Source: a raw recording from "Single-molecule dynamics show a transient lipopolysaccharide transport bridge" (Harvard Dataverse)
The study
The authors image single dye-labelled subunits (LptA, B, C, D or E) of the machine that carries LPS from the inner to the outer membrane of bacteria (inferred to be live Escherichia coli).

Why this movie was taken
It is one of several recordings comparing cells with and without arabinose induction of extra wild-type LptC; this one is induced (arabinose concentration unknown). Yellow to white: labelled LptC, the inner-membrane-anchored subunit (tag and dye unknown). Blue: cell bodies from one inverted phase-contrast still taken about 25 s earlier, repeated in every frame, so it cannot show change and may be offset. TIRF lights only the cell side next to the coverslip. 150 frames, 0.10 s apart, 0 to 15.2 s, from a 51 s recording; no stimulus during the movie. The view is a 30.7 µm spot-rich crop at 0.080 µm per pixel, smoothed and background-subtracted, with fixed contrast and no bleach or drift correction. Brightness and spot counts cannot be compared between movies. Spots may also vanish by bleaching, blinking or leaving the lit zone; some may be dye on the glass.

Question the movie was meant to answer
How do single labelled LptC molecules behave when extra LptC is made, compared with uninduced cells?

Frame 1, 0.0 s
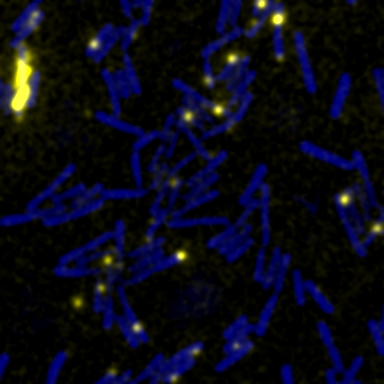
Gram-negative cells like these carry LPS to the outer membrane through a protein bridge. In work on E. coli, LptB2FG uses ATP to pull LPS out of the inner membrane and passes it to LptC, which is held there by a single transmembrane helix. LptC's periplasmic jellyroll domain hands it to LptA, which connects to LptDE in the outer membrane. An LptC molecule within a complete bridge is tethered to both membranes and should move little, whereas one outside it should diffuse faster through the inner membrane. The experiment asks whether extra wild-type LptC changes that behaviour, perhaps by competing with labelled copies for a limited number of transporter sites.

At this moment labelled LptC is sparse: most rods show no clear spot, and many of the others carry only one or two compact ones, as single-molecule tracking requires. Such compact spots suit molecules that moved little during the exposure, while fast ones could be blurred into the background, but one frame cannot establish mobility. One elongated body, probably one or two cells, is saturated with signal; it may be damaged and loaded with dye, so it is a poor guide to normal LptC. An isolated spot away from any cell is probably dye on the glass.

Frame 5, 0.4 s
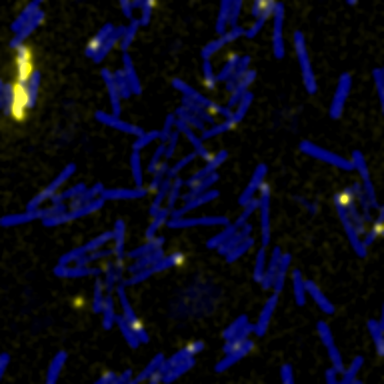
Labelled LptC is already showing mixed behaviour. A few copies hold their place to within about 0.1 µm through the first 0.3–0.4 s, including the brightest in the right-hand cluster and one in an upper-left cell. In E. coli, outer-membrane proteins and LPS do not diffuse measurably (PMC11912417), so LptC in a complete bridge should look this still, but the off-cell spot is just as still, so immobile dye would look the same.

Most other LptC spots that stay visible shift by roughly 0.2–0.5 µm, including a bright one near the end of a rod at the edge of a small cluster, so they are less tightly held. Several more fade or vanish within 0.1–0.3 s; bleaching, blinking or diffusion out of the lit zone could each explain that.

In the saturated body, the bright patches reshape between frames. Free dye would even out too fast for this, so slower membrane-bound label is more likely.

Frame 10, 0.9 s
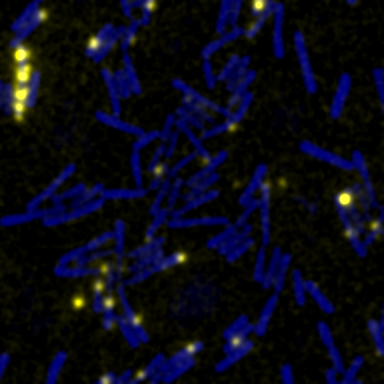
Most of the LptC that stays visible is not fixed but wandering slowly: between 0.4 and 0.9 s nearly every copy ranges over about 0.2–0.5 µm. Only the brightest one in the right-hand cluster is as still as the off-cell spot, so it alone looks anchored, whether in a bridge or as dye beneath the cell. A single-helix membrane protein in E. coli diffuses at about 0.4 µm²/s (PMC4276291), enough for most of a micrometre in this time. The copies we can follow are therefore slowed, perhaps because they sit in an inner-membrane LptB2FGC complex without its outer-membrane link, though faster ones may be blurred from view.

Several LptC spots emerge in the cell cluster beside the off-cell spot and brighten almost in place. They probably entered the lit zone or recovered from a dark state, but the off-cell spot brightens too, so improved focus may contribute. Another spot holds for about 0.3–0.4 s, then vanishes; bleaching, blinking and release from a bridge are indistinguishable here.

The saturated body resolves into separate foci from 0.7 s, probably as excess label bleaches. That further weakens free dye and favours crowded, membrane-bound label.

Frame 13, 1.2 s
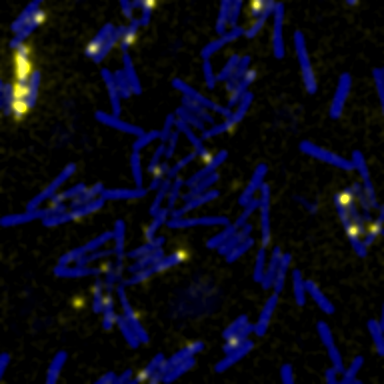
Labelled LptC that seems fixed by eye is mostly drifting. One copy near a rod end shifts about 0.4 µm in 0.3 s in small steps that mostly keep the same direction; a slow random walk in the membrane would often do that by chance over so few steps, so it need not mean transport. The right-hand cluster's brightest spot and the off-cell spot do not share the drift, which rules out stage movement.

Three other LptC spots in separate cells brighten almost in place, while several in the cluster beside the off-cell spot dim or vanish by 1.1 s, and two disappear elsewhere. Gains and losses together argue against a field-wide focus change, though local tilt remains possible because the off-cell spot dims too. Blinking, bleaching or leaving the lit zone would suit individual molecules; none of this shows that LptC is leaving bridges.

In the saturated body, foci merge and separate again between frames. Because they move relative to one another, crowded label moving in the membrane fits better than fixed clusters or a rigid cell rocking on the glass.

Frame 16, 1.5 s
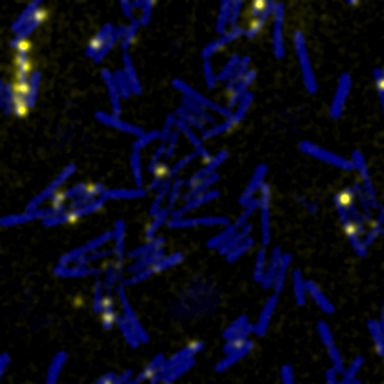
Labelled LptC again shows two clear patterns: some molecules stay confined, and some disappear abruptly. The bright copy at the rod end keeps its place and intensity through 1.4 s, then is gone by 1.5 s, and another in the central cluster drops sharply in the same step. Abrupt loss suits bleaching or blinking of a single dye; release into fast diffusion could also blur a molecule away, so neither loss shows a bridge coming apart.

One LptC near another cell end moves about 0.4 µm toward mid-cell, mostly after 1.3 s, while the off-cell spot stays put. That argues against stage drift and favours slow membrane movement or cell wobble.

Three LptC spots sharpen together in the left-hand cluster by 1.5 s. Independent captures by bridges would rarely coincide, so local refocusing or tilt is a strong alternative.

The saturated body dims and separates into about four foci, probably through bleaching of crowded label, although their shifting arrangement still gives little evidence of fixed assemblies.

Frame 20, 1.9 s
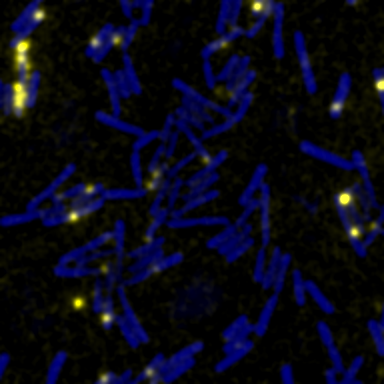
Labelled LptC shows more exchange between visible and dim states here, while its most confined copies hold on. The brightest copy in the right-hand cluster has barely moved, as docking in a bridge would predict, whereas its neighbour shifts about 0.3 µm.

In the central cluster, a compact LptC spot fades and spreads at 1.6 s, and signal then appears roughly 1 µm away. One freed or unbound molecule diffusing through the inner membrane could do this, but so could two molecules or adjoining cells. A spot also appears abruptly near the end of a previously blank rod at 1.9 s, through arrival, capture or dye recovery.

The three LptC spots in the left-hand cluster now act independently: one brightens, then vanishes by 1.8 s, while two remain. That weakens my local-refocusing explanation. The off-cell spot brightens sharply at 1.8 s, probably a dye fluctuation.

The saturated body's upper end dims, then recovers by 1.9 s, so bleaching alone cannot explain its changes; moving membrane label or wobble fits better.

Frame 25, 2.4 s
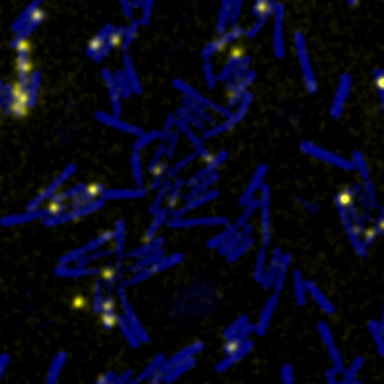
Labelled LptC shows here how easily dye fluctuation imitates capture. In a cell of the lower central cluster, weak signal at 2.1 s becomes a compact spot at 2.2 s that then barely moves through 2.4 s. A diffusing molecule stopping at a bridge would look like this, but a dimmer spot has been visible within about 0.4 µm of that place through much of the time since 0.5 s, so one slowly wandering copy with a fluctuating dye is more likely.

The spot that appeared at a blank rod's end at 1.9 s is gone by 2.0 s, so stable capture is unlikely there; a blink or brief pause fits better.

In the left-hand cluster, one LptC holds position while another fades almost in place over about 0.3 s, less abruptly than a typical single-dye bleach. A new spot appears over 1 µm away while the fading one is still visible, so these are probably separate molecules, not one jumping.

The right-hand cluster's brightest spot still has not moved, while a neighbour creeps roughly half a micrometre, so whole-cluster movement is unlikely.

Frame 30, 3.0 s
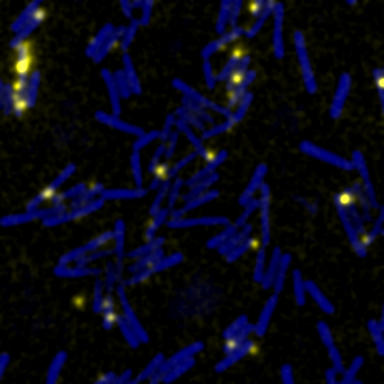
Labelled LptC now gives a better capture candidate. In the upper central cluster, spread signal at 2.7 s tightens over two frames into a bright compact spot that is still in place at 3.0 s. A diffusing copy stopping at a bridge would do this, but two frames of confinement cannot exclude a brief pause or dye recovery.

In the left-hand cluster, one LptC vanishes by 2.6 s as another brightens over 1 µm away on an adjoining rod. LptC cannot cross between cells, so these are probably separate molecules. The remaining copy there dims almost in place over about 0.5 s. The off-cell spot flickers repeatedly without moving, so such dimming need not mean release from a bridge.

The right-hand cluster's brightest spot remains fixed, now for about 3 s, while its neighbour creeps another half micrometre or so, mostly after 2.8 s. This continued contrast favours different degrees of restraint within the cluster, although dye under the cell would stay just as fixed.

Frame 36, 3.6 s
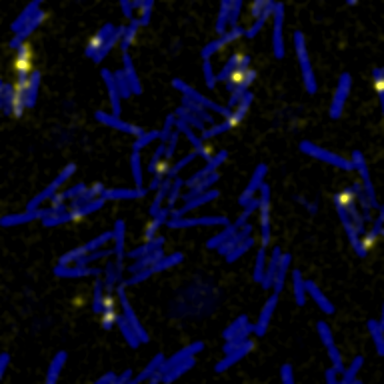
Labelled LptC now gives a candidate for release. In the left-hand cluster, the copy that appeared on the adjoining rod dims from 3.2 s as faint, spread signal appears beside it, and no compact spot remains by 3.5 s. A molecule leaving a bridge and diffusing would look like this, but bleaching plus a second molecule in a touching cell fits as well.

A copy in the central cluster shows why dimming alone is weak evidence: it fades at 3.2–3.3 s and recovers by 3.5 s, staying within about 0.3–0.4 µm. That suggests a restrained molecule with a fluctuating dye. Several other spots disappear by 3.3 s, while the brightest copies in the upper central and right-hand clusters persist, so a field-wide focus loss is unlikely.

Near the end of one upper-left cell, LptC brightens almost in place to become compact by 3.5 s, through capture, dye recovery or approach to the coverslip.

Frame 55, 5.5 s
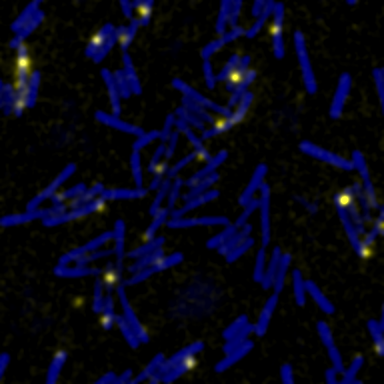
Some newly visible LptC now settles, as expected if it joined bridges. On a rod in the bottom group, a copy visible from 4.3 s moves about 0.7 µm in 0.3 s and then stays within roughly half a micrometre through 5.5 s; slowing while in view is harder to explain by dye recovery alone, although a change of molecule remains possible. In a cell at the top, another appears by about 4 s, bright by 4.1 s, and then stays within about 0.3 µm; dye recovery in a restrained copy would look the same. A spot seen on the bottom group at 4.2 s lay nearly 3 µm from the settled one, too far for typical membrane diffusion in 0.3 s, so it was probably a separate molecule.

Blinking accounts for some losses: the brightest upper central copy dims at 4.2 s and recovers in place by 4.5 s. In the central cluster, an LptC bright from 4.5 s stays visible for the rest of the interval but wanders about 0.8 µm and dims, so it is mobile or loosely held, not docked.

The right-hand cluster's brightest spot remains fixed. Its creeping neighbour splits in two, fades by about 5 s, and signal returns roughly 0.8 µm from its 3.6 s position, so what I called one loosely held molecule may be several.

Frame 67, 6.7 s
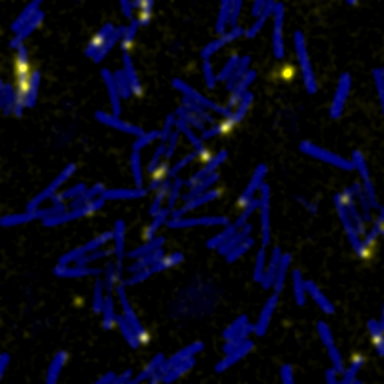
Labelled LptC gives its best capture candidate here, because the change of mobility happens in view. The central LptC that had wandered and dimmed brightens at 5.8 s after a last shift of about 0.4 µm, then stays within roughly 0.2 µm through 6.7 s. A copy docking into a bridge would slow like this, and slowing would also sharpen its spot, although a second molecule lighting up nearby could mimic it. In an upper-left cell, a copy visible since the start also stays within 0.2 µm through this interval.

The right-hand cluster's brightest spot loses most of its signal between 5.8 and 6.1 s, yet a dim remnant stays put through 6.7 s. Partial bleaching of several labels at a fixed site would do this, so calling it one copy was premature; a single dye turning dimmer fits too.

The upper central copy dims, recovers and is gone by 6.5 s, wandering less than about 0.6 µm while visible; bleaching explains this as well as release. Nearby, two foci about 1 µm apart at 6.3 s become one elongated spot by 6.5 s, perhaps molecules converging, though adjoining cells remain possible.

A very bright spot appears away from any mapped cell at 6.7 s, probably dye on the glass, so sudden arrival alone cannot establish capture.

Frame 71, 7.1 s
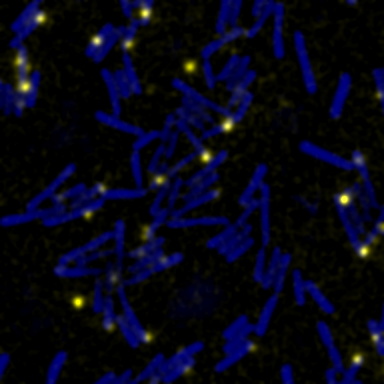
Labelled LptC in the right-hand cluster now shows reversible signal loss: its dim remnant brightens strongly from 6.9 s without moving. That weakens my earlier partial-bleaching explanation; one docked copy with a fluctuating dye fits better, although a second labelled copy arriving at the same site could also do it.

New confined signal appears near the end of an upper-left cell by 6.9 s and holds through 7.1 s, a capture candidate, but dye recovery remains equally possible. The central LptC stays docked or otherwise restrained, dimming at 6.8 s and recovering in place. Nearby, the elongated spot becomes compact about half a micrometre away, so its molecule or molecules are less tightly held. Another copy, at a rod end, holds position until 7.0 s and then vanishes, through bleaching, blinking or release.

The very bright off-cell spot lasts only one frame, while a different off-cell spot grows in place, so immobile brightening is not specific to docking.

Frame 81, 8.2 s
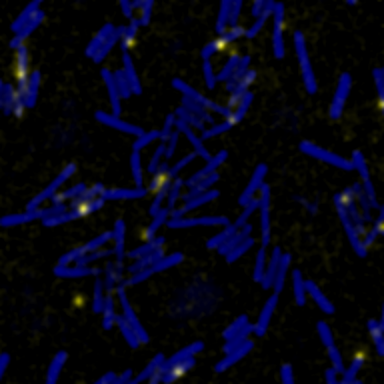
Labelled LptC loses more bright spots than it gains here, so bleaching or blinking is more likely than many bridges coming apart within a second. The central copy that stopped by 5.9 s stays in place through 7.7 s and is gone by 7.9 s, a visible stay of nearly 2 s, which sets only a minimum for any docking.

In the left-hand cluster, a spot that was weak at 7.1 s is bright by 7.3 s. It is not a clear capture: signal was already there at 6.3–6.5 s before dimming, and the bright spot then shifts by about 0.6 µm. A slowly moving copy with a fluctuating dye explains this best.

The right-hand cluster's fixed site dims, recovers by 7.7 s and dims again without moving, as a docked copy or a dye stuck beneath the cell would. Its neighbour near the rod end spreads and fades from 7.4 s. Between central rods, LptC signal shifts and elongates over roughly 0.8 µm, suggesting one mobile molecule or two nearby ones.

The saturated body falls to little more than a tenth of its starting signal by 8.0 s, as bleaching or dark-state entry of crowded label would predict.

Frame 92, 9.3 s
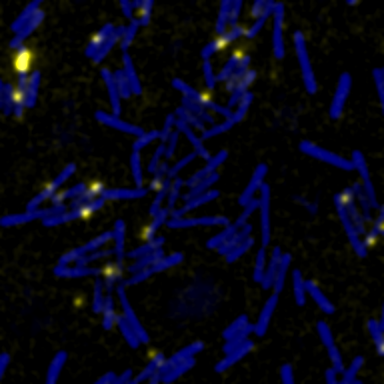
The saturated body partly recovers, the strongest event here: its signal, nearly lost by 8.5 s, rises about fourfold by 9.3 s, mostly at one end, which surges to saturation from 9.2 s. Bleached dye could not return, so much of the earlier loss was reversible. Blinking dyes, or part of the cell settling back into the lit zone, fit better; ordinary capture of one LptC could not supply so much signal.

Elsewhere, labelled LptC gains more persistent spots than it loses, reversing the previous interval. In the upper central cluster, a copy brightens from 8.4 s and holds place from 8.6 to 9.3 s, and another in the lower central cluster by 8.8 s shifts by about half a micrometre or less. Capture by bridges would look like this, but so would dye recovery, and an off-cell spot that appears and stays still from 8.8 to 8.9 s shows that brightening in place is not specific to docking. A copy on a neighbouring rod instead travels about 1 µm from 8.5 to 9.3 s, so it is probably diffusing outside any bridge.

The left-hand cluster's copy now stays within about 0.4 µm, and another brightens on an adjoining rod from 8.9 s. The right-hand cluster's fixed site dims, peaks at 8.9 s and dims again without moving.

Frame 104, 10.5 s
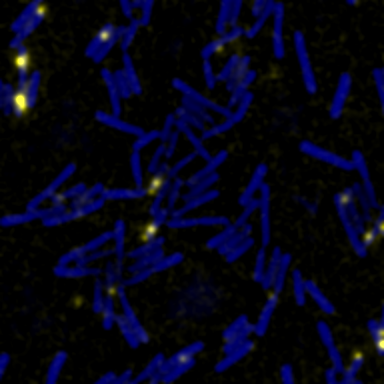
Two LptC spots in the left-hand cluster end almost together: both are visible until about 9.7 s and gone by 9.9 s. The lower one had been followed since 5.6 s, wandering within about a micrometre, so it was slowed but not fixed as a bridge would hold it. Near-simultaneous loss on adjoining rods could be chance bleaching or a local focus change; release is possible but unproven. A field-wide cause is unlikely, because the right-hand cluster's fixed site persists.

In the saturated body, the end that surged dims and resolves by 10.3 s into two foci about 0.6 µm apart, favouring several labels over a burst from one dye. Another focus farther along the same body brightens by 9.9 s, so signal is redistributing along it as label moves or individual dyes switch on and off.

In the upper central cluster, one LptC fades by 10.1 s, and two more persist until 10.3 s before dimming sharply. A new copy near a lower-right rod end shifts about 0.4 µm from 10.1 s, a slow drift that dye recovery in a restrained copy would explain as well as capture.

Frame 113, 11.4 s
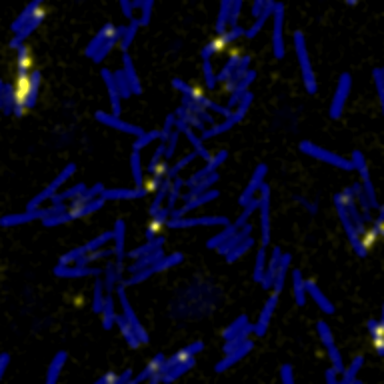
Labelled LptC gains several confined spots, the clearest on a rod in the upper central group: nothing is resolved there at 10.8 s, then a compact spot appears at about 10.9 s and stays put through 11.4 s. A copy joining a bridge would look like this, but so would dye recovery in one already docked. Nearby, a dim LptC spot stays almost in place and brightens sharply from 11.2 s, which favours a change in dye output over a new arrival.

The right-hand cluster's fixed site surges at 11.0 s and falls back by 11.2 s without moving, and an off-cell spot does the same at 10.8 s, so neither surge needs LptC binding or release. In a lower central group, another LptC holds still for about 0.4 s and then vanishes; the lower-right rod-end copy is lost after 10.6 s, with only a faint return.

In the central cluster, a second spot emerges about 1.5 µm from a persisting one, so these are probably separate molecules. The saturated body's foci keep rearranging relative to one another, as mobile, crowded label would and a rigidly wobbling cell would not.

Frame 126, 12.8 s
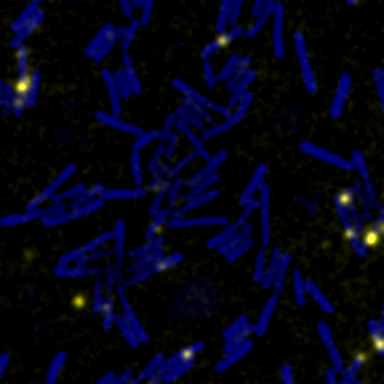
Labelled LptC loses several of its slow spots in the centre while signal holds or grows on the right, so a field-wide focus loss is unlikely. In the central cluster, two spots stay within about 0.2 µm and a third shifts about 0.4 µm until 11.8 s, and then they dim one after another. Staggered bleaching or blinking fits this well; releases from bridges could also do it, but no moving signal is seen leaving.

Two dimming copies come back: one in the upper central group fades by 12.0–12.3 s and one in the bottom group by 12.0 s, each returning close to where it was lost. Restrained molecules with fluctuating dyes explain that best.

In the right-hand cluster, a dim spot brightens by 11.6 s and stays within about 0.4 µm through 12.8 s. Because its weak signal was already there, dye recovery is at least as likely as capture. Elsewhere, one LptC on a lower-right rod stays within about 0.4 µm from 11.6 to 12.3 s, then vanishes.

The saturated body dims to one main focus and loses about half its signal by 12.8 s; bleaching could do that, but its earlier recovery shows that such losses can be reversible.

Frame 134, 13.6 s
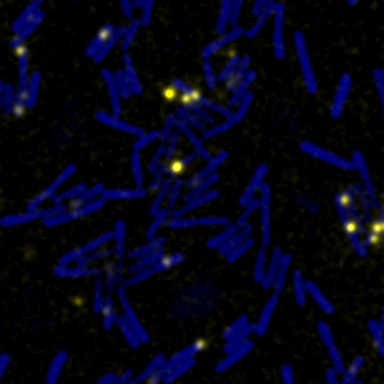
Labelled LptC gives a clear mobile track here: in the bottom group, a copy moves about 1.3 µm along a rod to its end between 12.8 and 13.6 s, in small steps visible throughout. That is about as fast as a free single-helix membrane protein would spread in E. coli (about 0.4 µm²/s; PMC4276291) and several times faster than most LptC visible here. It is therefore probably diffusing in the inner membrane outside a bridge, although the steady direction leaves movement of its cell possible. If it is the copy I called restrained, stable docking no longer fits.

In the central cluster, an intense spot appears by 13.1 s and stays fixed through 13.6 s, as capture would predict. Its unusual brightness and near-perfect stillness also suit dye on the glass, like the equally bright off-cell spot that appears beside the upper central cluster at 13.6 s. In an upper-left cell, signal brightens from 12.9 s and then drifts about 0.4 µm; it had faded there earlier, so dye recovery is at least as likely as capture.

The right-hand cluster's brightest signal dims and resolves into two foci about 1 µm apart by 13.3 s, suggesting several labels, while another spot there barely moves.

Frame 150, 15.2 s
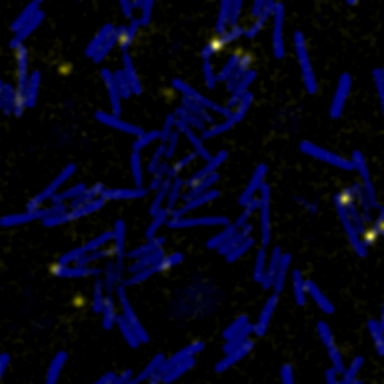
Labelled LptC gives a candidate for separation here, but a weak one. In the central cluster, the intense spot stays fixed as a second spot emerges beside it at 14.1 s and is about 0.8 µm away by 14.4 s; signal then sits about 1.6 µm away at 14.6–15.0 s. One of two copies leaving a shared site would look like this. However, faint signal is already present at the farther place at 14.3 s, while the second spot is still beside the first, so separate molecules are more likely. The original spot is as still as dye on glass and dims to a trace by 15.2 s; the neighbouring off-cell spot also fades in place.

The bottom-group copy that travelled to the rod end pauses there until 14.1 s, then vanishes, so its mobility was not constant. Another LptC at the lower left creeps about 0.7 µm in a second, as a loosely held molecule might. New confined spots appear in an upper-left cell, from about 14.6 s, and at the top, while one right-hand site dims and recovers unmoved. The saturated body ends below a tenth of its starting signal.

This induced recording contains confined and mobile LptC, but on its own cannot show what induction changed.

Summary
Labelled LptC is mostly slow rather than fixed. In work on E. coli, LptC sits in the inner membrane, receives LPS from LptB2FG and passes it through LptA toward LptDE (PMC6744409). Outer-membrane proteins there are immobile (PMC11912417), so a copy in a complete bridge should barely move, while an unbound copy should diffuse.

The copies we can follow spread steadily, with a mean squared displacement of about 0.1 µm² in 0.5 s. That is roughly 0.05 µm²/s, several times slower than a single-helix membrane protein (0.4 µm²/s; PMC4276291), and far more movement than off-cell dye shows. One right-hand site stays fixed from 0 to 15.2 s through large dips and recoveries, as still as dye on glass. A central copy stops wandering at 5.8 s and holds until 7.7 s, the best capture candidate. A bottom-group copy runs about 1.3 µm between 12.8 and 13.6 s. Off-cell spots flicker without moving, so dye behaviour could explain many gains and losses. The saturated body fades to about a tenth by 8.0 s, recovers to about half its starting signal by 9.5 s, then fades again, so its losses are not simple bleaching.

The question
This movie answers the question only partly. With extra LptC induced, most trackable LptC moves slowly, a few copies stop or stay still (5.8–7.7 s; the right-hand site, 0–15.2 s), and some move fast (12.8–13.6 s). If extra LptC competes for a limited number of transporter sites, the mobile share of labelled copies should rise. Measured the same way, half-second stretches of motionless on-cell label made up 18% here, 8–28% in three other induced recordings and 31–36% in two uninduced ones, while the moving copies spread at similar rates in all. That direction fits competition, but it is not proof: dye under cells, estimated from off-cell spots, could supply nearly half of the still stretches here and about half in one uninduced field, a few long-lived spots dominate the counts, and there are few recordings. Fast molecules may blur out of view at 0.1 s, biasing what we see toward slow ones. Nor can I separate release from bleaching, or capture from dye recovery. Tracks pooled from many cells, with a dye-only control, are needed.

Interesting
1. One site stays fixed for the whole movie near a rod end (0–15.2 s). It could be a very stable bridge, one site refilled by several copies, or dye stuck beneath the cell. I lean toward dye: it moves no more than the off-cell spot, and with one such long-lived spot off the cells, about one under the cells is expected by chance. Slower time-lapse at lower light, two-colour LptC labelling, and an LptC mutant that cannot join the complex would help separate these.

2. Most LptC moves at an intermediate speed instead of diffusing freely or staying fixed, and some copies change speed (4.5–7.7 s, 12.8–14.1 s). A copy in an upper-left cell stays within about 1 µm for nearly 8 s. They could be in partial complexes, such as LptB2FGC without a link to the outer membrane. My confidence is moderate that the motion is real, because neighbouring spots hardly move together, and low about the cause. Tracking after LptA or LptD depletion would test it.

3. One elongated body carries far more signal than its neighbours, and its foci rearrange independently, at about the speed of LptC in other cells, before and after the recovery at 8.5–9.5 s. It may be a damaged, dye-loaded cell or a cell with unusually high labelled LptC; cell-to-cell variation in arabinose induction could contribute if the extra LptC is labelled. Movement typical of LptC argues against free dye, but does not decide. A viability dye and an independent measure of LptC in single cells would.

